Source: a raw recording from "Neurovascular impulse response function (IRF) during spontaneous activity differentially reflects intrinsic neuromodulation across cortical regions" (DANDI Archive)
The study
The authors image the dorsal cortex of awake, head-fixed mice at rest, tracking neuronal calcium, a neuromodulator and haemoglobin together, with pupil, whisking and body movement as measures of arousal.

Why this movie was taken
It is one of many resting-state recordings, made to compare the signals across spontaneous changes of state; it was not chosen for what it shows. Female Thy1-jRGECO1a mouse with EEG electrodes; windows over both hemispheres, anterior up (possibly rotated or mirrored). Left: population calcium (jRGECO1a). Middle: norepinephrine (GRAB-NE). Right: total haemoglobin, i.e. blood volume; dilating vessels brighten. Each pixel is shown as change from its own clip median, brighter being more; outside the exposed cortex is black. Single cells are not resolved. 181 frames, 0.3 s apart, 0-54 s; middle and right panels have every second frame interpolated. Fluorescence was corrected for haemoglobin absorption, but vessel artefacts can remain; motion and bleaching were not corrected. No spatial scale. No stimulus. Separate behavioural records: pupil about 13-17% of eye diameter until 38 s, then widening to about 50% by 42-44 s and staying there; whisking and movement are higher from about 36 s.

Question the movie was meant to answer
How do calcium, norepinephrine and blood volume vary across the cortex during spontaneous activity, and does their relationship depend on arousal?

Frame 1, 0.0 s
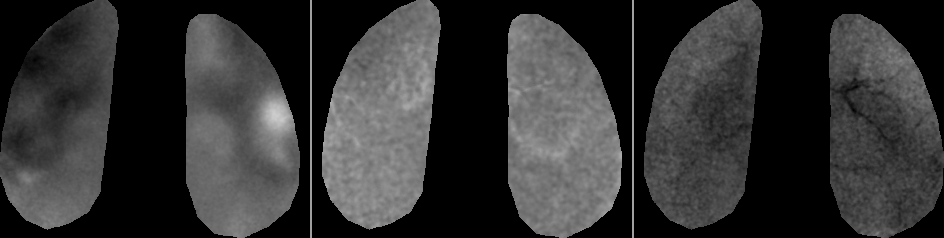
The dorsal cortex is a sheet of neurons supplied by pial arteries and bathed in norepinephrine from locus coeruleus axons. Thy1-jRGECO1a reports pooled calcium in excitatory, mostly pyramidal, cells and their processes, and GRAB-NE reports extracellular norepinephrine. Total haemoglobin follows vessel calibre. In other work, local firing dilates arterioles about a second later, whereas norepinephrine, which rises with arousal, can constrict them and desynchronise cortical activity. With no stimulus, the recording asks how these influences combine as the animal's state drifts.

The mouse begins in low arousal, with a small pupil in the separate record. Its neurons are active in patches: calcium is high in a lateral, probably somatosensory, focus of one hemisphere, while much of the opposite anterior cortex is below its own median and has only a weak posterolateral spot. Norepinephrine is nearly even across both hemispheres, so it does not mirror that focus; the faint curved lines probably are residual vessel artefacts. Blood volume is mostly below its clip median, about 0.5 uM on average. A branching surface vessel stands out as especially low; it runs in from the midline, where large veins drain to the sagittal sinus, so it is more likely a vein than an artery. One frame cannot show whether blood will follow the calcium focus.

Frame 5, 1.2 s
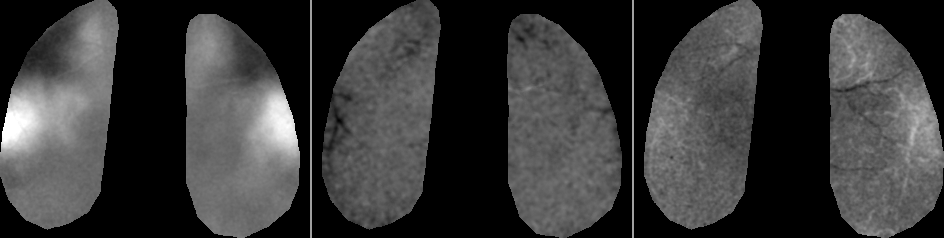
The lateral, probably somatosensory, cortex has become active in both hemispheres. Its pyramidal cells were first active on one side, and the matching area opposite joined within 0.3 s, probably through callosal axons or shared thalamic drive. The activity comes in bursts: calcium dips at 0.6 s, more on the side that led, then recovers on both sides by 1.2 s and spreads medially in the hemisphere that joined later. Anterolateral cortex stays low on both sides, so this is regional activity, not general activation.

Blood volume rises in two steps. It climbs over both whole hemispheres by 0.6 s, by roughly 0.8 uM, too broad and too soon to be a response to the lateral burst alone. Over the lateral focus it then keeps rising to 1.2 s while the cortical average pauses, most clearly on the leading side, where branching vessels fill. That local excess fits dilation driven by lateral firing. The large dark vessel remains low.

GRAB-NE falls across both hemispheres as blood rises, and most along vessels, so haemoglobin absorption probably explains much of the drop; there is no sign of an arousal surge.

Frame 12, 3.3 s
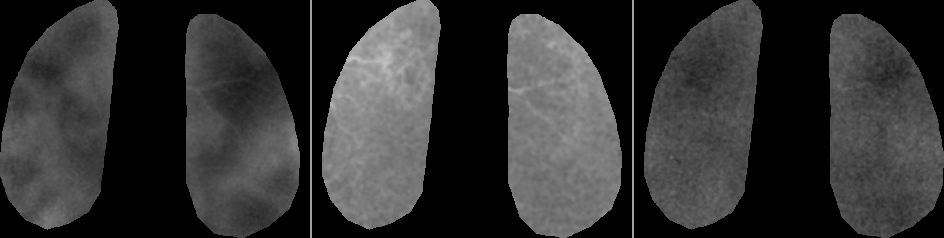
Lateral cortex ends its burst and blood volume completes a rise-and-fall cycle. By 1.5 s the lateral pyramidal populations fall silent while more medial patches stay active, with posterolateral spots at matching sites in both hemispheres by 1.8 s. Calcium drops at 2.7 s, mainly in the hemisphere that led before; a lateral burst returns at 3.0 s, far stronger on the other side, and is gone by 3.3 s. This alternation suggests synchronised up and down states of low arousal.

Blood volume peaks near 2.4 s and then falls across both hemispheres; the brief burst at 3.0 s has not reversed this. The large anteromedial vessel, low at 1.2 s, fills by 1.8 s, after the lateral branches. If it is a vein draining to the midline, this late filling is blood passing downstream, not dilation spreading upstream.

GRAB-NE is lowest around 1.8-2.4 s, then rises broadly, most in one anterior cortex. Blood is already falling when this rise begins, and vessel lines switch from dark to bright, so haemoglobin artefact is likelier than norepinephrine-driven constriction.

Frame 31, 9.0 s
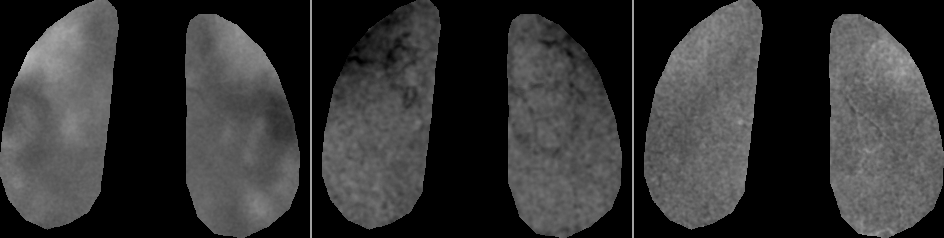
The cortex keeps cycling through regional up and down states, now strongly matched between hemispheres. At 4.2 s the lateral, probably somatosensory, populations fall silent on both sides with sharp borders; at 6.0 s posterior cortex is silent while more anterior patches stay active. At 6.6 s lateral cortex on both sides fires one strong burst, which collapses within 0.3 s, and by 7.8 s lateral and posterolateral cortex are silent again. Such mirrored states suggest that callosal or shared thalamic drive coordinates regional networks. By 8.1 s activity spreads widely, then fades by 8.4 s, leaving anterolateral patches to 9.0 s.

Blood volume is high posteriorly at 6.0 s, about a second after medial and posterolateral firing. It is near its low at 7.2 s and recovers only by 9.0 s, mainly anteriorly, so the brief lateral burst brings no clear local dilation, whereas the anterior rise fits the later anterior activity. Some of this slow, bilateral swing may be vasomotion.

GRAB-NE moves opposite to blood, falling sharply between 8.4 and 9.0 s as vessels darken. This speed and pattern favour residual haemoglobin absorption, and the pupil stays small.

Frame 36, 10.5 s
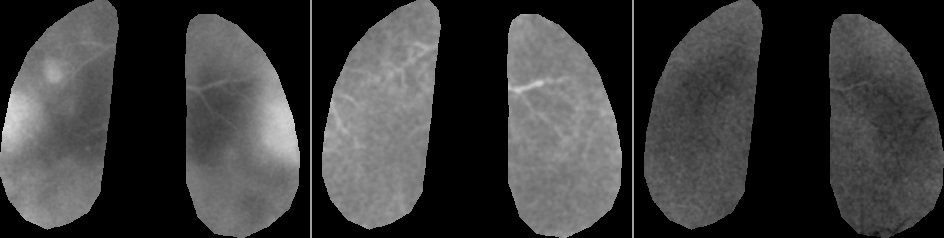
The lateral, probably somatosensory, cortex fires a strong bilateral burst at 10.5 s, within 0.3 s of a brief calcium dip there. Pyramidal populations had held only modest, shifting patches until 9.9 s, and by 10.2 s much of the medial and lateral cortex had fallen quiet. Medial cortex stays low during the burst, and a small anterior focus appears in one hemisphere without a clear partner, so coupling between hemispheres is regional.

Blood volume is nearly steady until 10.2 s and then starts to drop in both hemispheres. Average calcium since 9.0 s has been slightly higher than before, so waning firing is a weak explanation. The new burst is too recent to have dilated vessels.

GRAB-NE rises broadly, by about 1.7% between 9.6 and 10.2 s, while blood has fallen by no more than 0.2 uM. Absorption alone therefore seems too small, and the rise comes before the fall in blood. The pupil stays small, but the separate record shows slightly more whisking and movement at 8-10 s. A brief norepinephrine pulse followed by constriction is possible; so is slight movement, since bright vessels also cross the calcium map.

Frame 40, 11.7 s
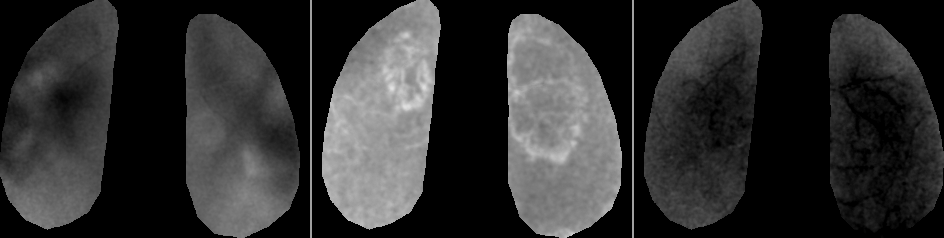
The cortex ends its lateral burst within 0.3 s, and its pyramidal populations then pass through brief regional states. Matching anterior foci are active by 11.1 s, so the earlier one-sided focus gains a partner. Lateral cortex falls silent most deeply on one side at 11.4 s. By 11.7 s activity is low across much of both hemispheres, with the deepest silence now more medial in that same hemisphere.

Blood volume drops steeply by 10.8 s and reaches its lowest level so far at 11.4-11.7 s, about 1.1 uM below median in one hemisphere and 1.7 uM in the other. Its vessels darken, the large anteromedial one included. No clear dilation follows the lateral burst after 1.2 s, so such a short burst was probably outweighed by the ongoing decline.

GRAB-NE stays high and develops stationary, unequal anteromedial rings from 10.8 s, overlapping the low-volume cortex. Locus coeruleus axons should release norepinephrine more diffusely, so the rings probably reflect fixed, uneven sensor or tissue combined with imperfect haemoglobin correction. The broader rise started before blood fell, so a small real norepinephrine pulse, with some constriction, remains possible although the pupil stays small.

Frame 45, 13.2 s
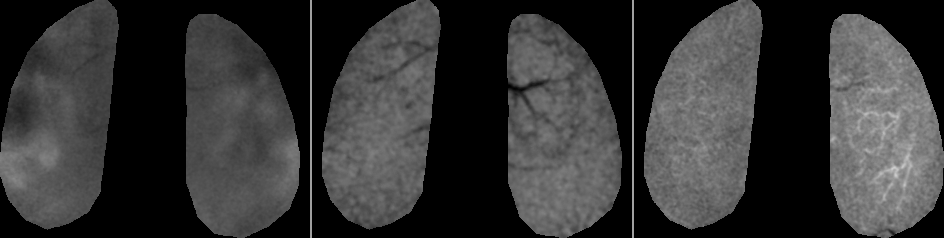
The cortex fires a strong bilateral burst, and its blood supply swings from low volume to refilling. Matching lateral pyramidal populations fire at 12.0 s. By 12.3 s anterior cortex is deeply silent on both sides while a band across middle and posterolateral cortex is active. Silence then shifts to lateral cortex at 12.6 s, and only weak patches, mostly posterolateral, remain by 13.2 s.

Blood volume stays at its lowest to 12.0 s and recovers fastest after 12.6 s, by 1.4 to 2 uM within 0.6 s. Fine branches fill posterolaterally first in one hemisphere, then more medially, overlapping the band active about 0.6-0.9 s earlier, which fits dilation of downstream arterioles by local firing. The first rise is early enough that activity before 12.0 s may contribute, and a swing this large in both hemispheres may include vasomotion. The large anteromedial vessel still lags, as expected of a vein filling after the tissue. The other hemisphere fills more diffusely despite similar firing.

GRAB-NE falls as blood returns and its rings vanish, favouring imperfect haemoglobin correction over local release. Its darkest vessel is not the fullest one, so oxygenation may also contribute.

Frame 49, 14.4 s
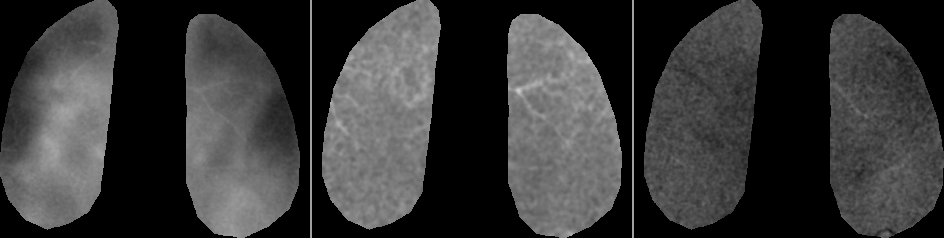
The cortex moves through a fast regional burst, with matching populations active in both hemispheres. Pyramidal populations in middle and anteromedial cortex become active by 13.5 s. By 13.8 s a strong lateral band fires on both sides while posteromedial cortex is silent. Activity then shifts anteriorly, with a compact anterolateral focus on one side at 14.1 s. By 14.4 s lateral and far anterior populations are silent, leaving medial and posterior cortex active. This order suggests an up state spreading between connected regions, though sequential thalamic drive could look similar.

Blood volume falls steeply after its peak at 13.2 s and the fine branches fade, probably following the quiet at 12.6-13.2 s; the new burst is too recent to reverse it. The anteromedial vessel running from the midline stays full longest, fitting late venous outflow.

GRAB-NE falls until 13.8 s, then rises broadly as blood leaves. The rings return inverted, dark, in the same cortex before fading, strengthening the case for a haemodynamic or correction artefact.

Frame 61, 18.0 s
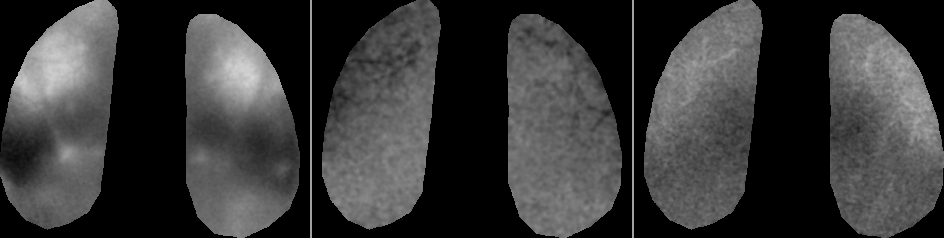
The cortex carries activity from lateral to anterior populations in both hemispheres, and blood volume follows regionally. As medial activity fades, pyramidal populations form a diagonal band across middle cortex by 15.6 s, then a strong bilateral lateral burst at 16.2 s. The burst shrinks to the lateral edge, lasting longer on one side. By 17.4 s a silent zone spans middle and medial cortex; by 18.0 s matching anterior foci fire above silent middle and lateral cortex. This sequence suggests an up state passing between connected areas, but sequential thalamic drive remains possible.

Blood volume rises laterally by 17.4 s, about 1.2 s after the burst and most where firing lasted longest, as expected if local activity dilates arterioles. By 18.0 s both anterolateral cortices fill while posteromedial cortex stays low; the anterior rise probably began with weaker firing before the peak.

GRAB-NE darkens along vessels, first laterally, then anteriorly, where blood rises. With a small pupil, this favours residual haemoglobin absorption over regional norepinephrine loss.

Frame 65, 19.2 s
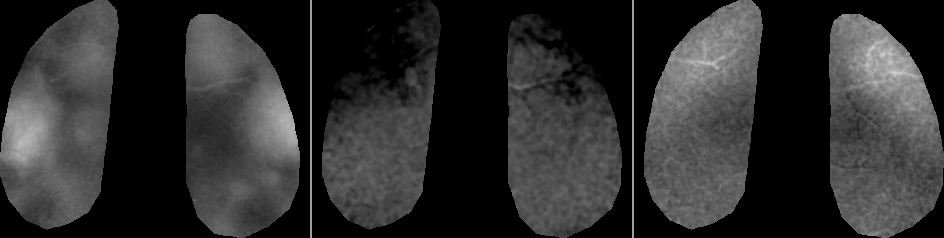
The cortex ends its anterior up state and starts a new lateral burst, while blood keeps filling anterior vessels. Anterior pyramidal populations quiet within 0.3 s. By 18.6 s a lateral edge focus fires in one hemisphere only; matching posterolateral patches follow at 18.9 s, then strong bilateral lateral firing at 19.2 s above quiet medial cortex. The one-sided start suggests callosal recruitment, although unequal thalamic drive is possible.

Anterior blood volume climbs to about 18.6 s, when pial branches stand out, and stays high after the firing has faded. This fits delayed, regional dilation; posteromedial cortex remains low, and the lateral burst is too recent to have dilated its vessels.

GRAB-NE falls anteriorly, first along vessels, then more widely, and dims posteriorly after 18.6 s. It is lowest in one hemisphere though the other fills at least as strongly, and keeps falling as blood levels off. One vessel turns bright in all three signals. Haemoglobin correction therefore probably errs unevenly; a real norepinephrine decline may add to it.

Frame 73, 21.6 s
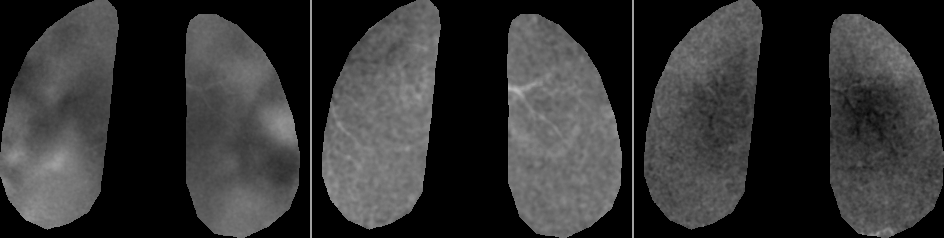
The cortex flips between opposing regional states in both hemispheres. The lateral burst peaks at 19.5 s, far stronger in one hemisphere, alongside matching far-anterior foci and silent anterolateral cortex. By 20.1 s the more active lateral population has fallen quiet. Anterolateral cortex is deeply silent on both sides at 20.4 s, with the silence reaching lateral cortex in the hemisphere that fired less; then matching foci fire there at 20.7 s while lateral cortex goes silent on both sides. Such an abrupt reversal fits down-to-up transitions with shared drive or callosal coupling. By 21.6 s only weaker, less symmetrical patches remain.

Anterior vessels lose blood by 20.1 s, probably following the earlier anterior quiet, and low volume then deepens across anteromedial cortex. Lateral cortex stays relatively fuller, but shows no large rise after its burst, so firing strength alone does not predict dilation. The anterolateral foci have not reversed the decline either.

GRAB-NE rises broadly by about 1.5% between 21.0 and 21.6 s, and an anteromedial vessel turns bright. Blood falls by only 0.2-0.3 uM meanwhile, so simple absorption looks too small. The pupil stays small; slight movement, oxygenation or a brief norepinephrine fluctuation could each contribute.

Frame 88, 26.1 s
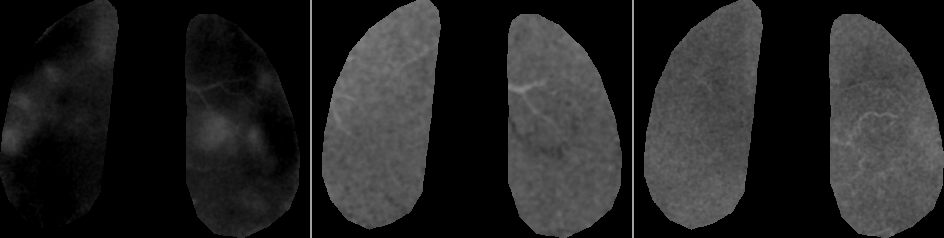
The cortex passes from alternating regional up states into its most widespread down state so far. Posterior and middle pyramidal populations fire at 22.2 s while anterior cortex is silent. By 23.1 s matching anterior and posterolateral foci flank silent lateral cortex on both sides. Lateral firing resumes mainly in one hemisphere at 24.0 s, then becomes strongly bilateral at 24.6 s. By 26.1 s nearly all populations are quiet, leaving weak patches, lateral in one hemisphere and more medial in the other. This resembles the slow waves of drowsiness or non-REM sleep, which would fit the small pupil, but calcium alone cannot establish sleep.

Anteromedial blood volume recovers after 22.2 s. Posterior cortex then fills by 25.2 s, probably reflecting accumulated firing, and a curved vessel in one hemisphere stays full at 26.1 s as surrounding volume slips. The widespread silence is probably too recent to explain that decline.

GRAB-NE darkens along anterior vessels around 23.1-24.0 s, then recovers without a clear surge, so the silence has no distinct norepinephrine counterpart here.

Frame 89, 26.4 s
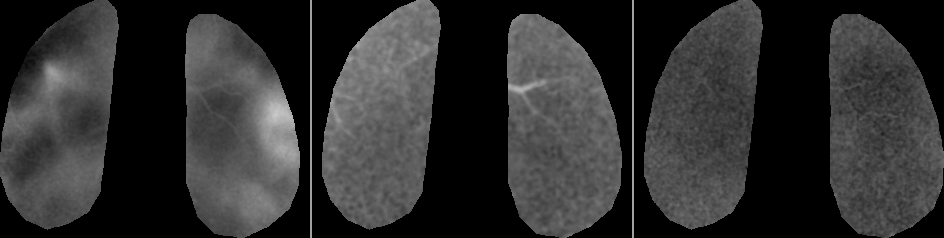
The cortex leaves its widespread down state within 0.3 s, as pyramidal populations over most of both hemispheres become active again. The rebound is strongest in lateral, probably somatosensory, cortex of one hemisphere, among the quietest tissue at 26.1 s. The more medial patch that stayed active through the silence barely changes and is now relatively low. The opposite hemisphere is only partly recruited: an anterolateral focus brightens, but nearby lateral and middle cortex stay quiet, so no equally strong mirror burst has formed yet. Such an abrupt return fits a down-to-up transition, probably driven by thalamic input or recurrent excitation that reaches the two sides unequally.

Blood volume keeps falling across both hemispheres, and the curved vessel loses most of its contrast; that is fast for constriction alone, so slight movement may contribute. The new activity is too recent to have dilated vessels.

GRAB-NE shows no broad surge, so this up state has no visible norepinephrine trigger; its bright anteromedial vessel probably remains an artefact.

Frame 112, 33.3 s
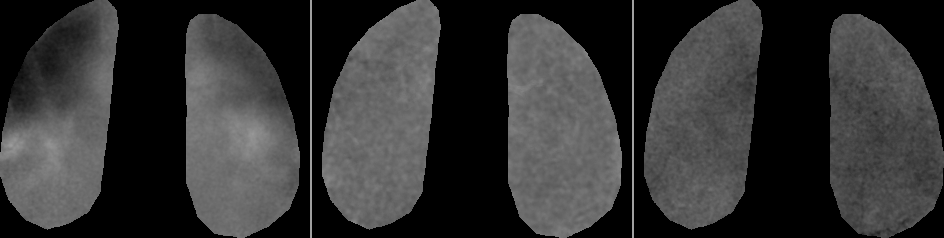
The cortex drops back into a second widespread down state and then cycles through strong mirrored up states. By 27.0 s anterior and lateral pyramidal populations are deeply silent on both sides. At 27.3 s medial cortex fires a strong bilateral burst that lasts about 0.3 s, with no movement in the separate record. Lateral cortex then fires on both sides at 28.5 s, strongest in one hemisphere. At 28.8 s a small silent spot sits anterolaterally on both sides, and at 30.0 s anterior cortex is active in both hemispheres, quieting by 30.9 s. It is deeply silent at 33.0 s, and by 33.3 s matching middle-to-lateral foci fire. Callosal or shared thalamic drive would explain this pairing.

Medial blood volume rises by 0.7-1 uM from 27.0 to 28.2 s, about a second after the medial burst, and is gone by 28.8 s. Blood is low at 30.0 s, then rises anteriorly to 31.2 s and fades by 33.3 s, fitting brief dilation after anterior firing. The stronger lateral burst leaves no clear local rise.

GRAB-NE darkens anteriorly along vessels as blood arrives, then evens out. With the pupil small, haemoglobin artefact remains likelier than local norepinephrine loss.

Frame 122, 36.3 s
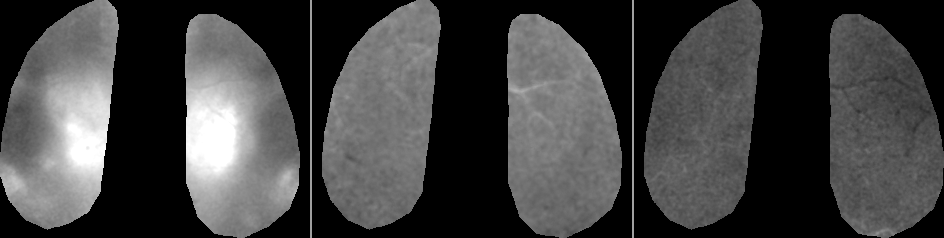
The cortex breaks from its patchy cycling into the strongest burst so far, centred on medial rather than lateral populations. Until 35.4 s pyramidal cells fire only in weak, shifting patches; at 35.7 s one hemisphere's middle cortex is quiet, with a narrow anterolateral strip active beside it. Medial cortex is already firing on both sides at 36.0 s, and by 36.3 s a broad medial zone fires intensely, with smaller matching posterolateral foci, while the lateral cortex between stays low. The separate record shows whisking and movement rising from about 36 s, so this is probably limb and trunk sensorimotor cortex driven by motor commands and body feedback. A similar but briefer medial burst at 27.3 s came without recorded movement, so an unusually large spontaneous up state is also possible; the pupil is still small.

Blood volume falls from 34.2 to 36.0 s, most in one hemisphere, where pial vessels darken; the burst is too recent to dilate them.

GRAB-NE brightens along anteromedial vessels and more weakly in tissue, peaking at 36.0 s just as blood is lowest and slipping back by 36.3 s. That mirror-image timing favours absorption, so early norepinephrine release is unproven.

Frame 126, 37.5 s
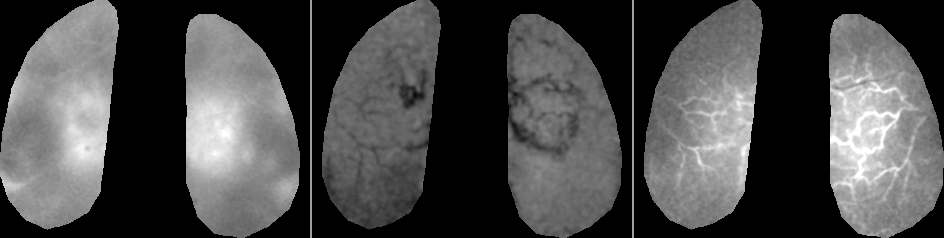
The medial burst now triggers the clearest functional hyperaemia so far. Pyramidal firing fades by 36.6 s in one hemisphere, stays intense until 36.9 s in the other, and remains moderately raised in both, probably sustained by movement. Medial blood volume is already rising at 36.6 s. A looping, interconnected network of probable pial arteries then fills steadily to 37.5 s, most strongly where firing lasted longest. Long branches entering from the lateral edge, probably middle cerebral artery trunks, fill last, over cortex that stayed quiet. Dilation therefore probably travels upstream through the arterial wall; retrograde dilation of pial arteries has been measured in awake mice [PMC7481125].

One large anteromedial vessel running to the midline stays dark beside these filling arteries, as expected of a draining vein. In other work such veins lose haemoglobin at movement onset, before cortical arteries fill [PMC11931294].

GRAB-NE darkens along vessels and in unequal medial rings as blood arrives, which favours residual absorption, perhaps with slight movement. The tissue signal falls less than its resting relation to blood would predict, so an early norepinephrine rise may be hidden here, but none can be established.

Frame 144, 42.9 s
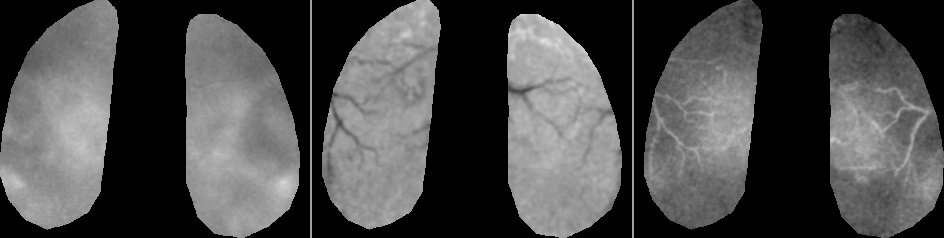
The cortex now moves from a local burst toward sustained arousal, with the most convincing norepinephrine rise so far. Medial blood volume peaks around 38.4 s, about 2 s after peak firing, stays high to 39.6 s, and long lateral branches fill too. By 40.2 s the hyperaemia recedes as firing has waned. Posterolateral foci, possibly whisker-related sensory cortex, then fire on both sides, and by 40.5 s medial populations have joined them; this broad second activation lasts until about 42 s. Medial blood rises again modestly at 41.4 s, then falls, leaving anterior cortex low by 42.9 s.

GRAB-NE is lowest at 38.4 s, where blood peaks, so that trough is probably absorption. It rises about 1.5% between 40.2 and 40.8 s while blood is nearly steady, dips at 42.0 s, then climbs across both hemispheres to 42.9 s, including between vessels, as the pupil widens. This fits diffuse locus coeruleus release, possibly helping constrict anterior vessels, although paired dark and bright vessel edges near 41 s betray movement and falling blood exaggerates the last climb. The suspected anteromedial vein gains contrast only as arteries fade, consistent with late venous filling.

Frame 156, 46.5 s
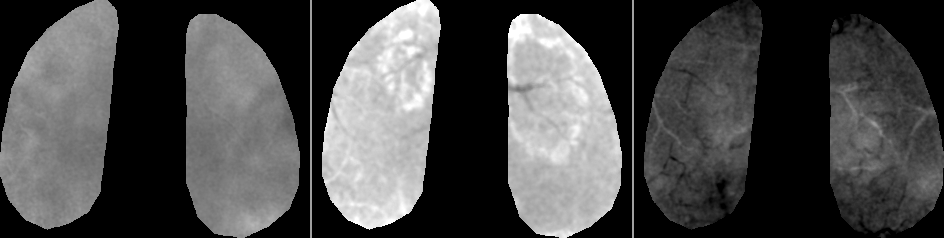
The cortex settles into a quieter, more uniform aroused state while its vessels give back the blood gained since 36 s. Pyramidal activity flattens: posterolateral foci and medial activity fade by 44.7 s, and only small foci flicker posteriorly at 45.9 s. The large mirrored up and down states are missing, as expected with the pupil wide.

Blood volume drops first posteriorly, then by about 1.5 uM across both hemispheres from 44.4 to 46.5 s. It ends only about 0.5 uM below median, well above its low at 11.4-12.0 s, although posterior cortex in one hemisphere reaches its lowest yet. Lateral arterial branches lose volume, and the medial vessel that stays full longest is probably a vein. Much of this could be recovery from the hyperaemia. Yet average calcium remains about 3% above its low-arousal level while blood is no higher than then, so added constriction by norepinephrine is plausible.

GRAB-NE holds until 44.4 s, dips at 45.0 s, then climbs by about 2% as blood falls; vessels and the unequal anteromedial rings turn bright. Allowing for how the two moved together at rest, norepinephrine probably stays high but rises little further. Blood falls before this climb, so cause and artefact remain entangled.

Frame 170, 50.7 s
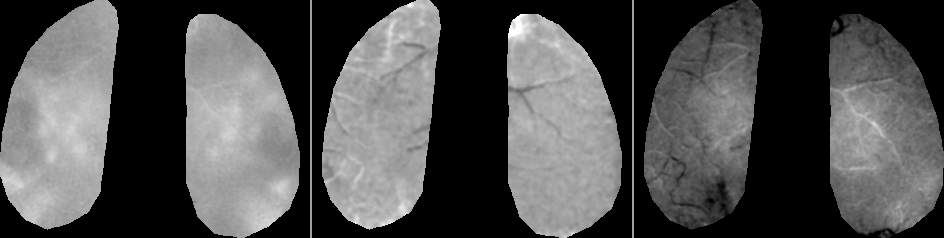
The aroused cortex recruits regional populations again, and blood returns. Calcium is flat until 47.1 s, then small lateral foci fire on both sides at 47.4 s. By 48.0 s medial pyramidal cells fire on both sides while lateral cortex is quiet, a weaker version of the 36.3 s burst and probably related to movement; a second pulse follows at 48.6 s and fades by 49.2 s. Posterolateral foci fire at 50.1 s, stronger in one hemisphere, and medial firing returns more broadly by 50.7 s. Mirrored patterns therefore persist while the pupil is wide.

Blood volume, low near 47.1 s, has already recovered by 0.6-0.9 uM at 48.0 s, too soon to be a response to the medial burst at that moment. Medial tissue and arteries fill further by 50.1 s, about 2 s after the first burst, while posterior cortex in one hemisphere stays low. Local dilation can therefore still overcome any norepinephrine-driven constriction.

GRAB-NE drops sharply between 47.4 and 48.0 s and its rings fade, more than the blood rise would predict, then changes little as blood climbs. Oxygenation or movement probably contributes; a real norepinephrine decline remains possible.

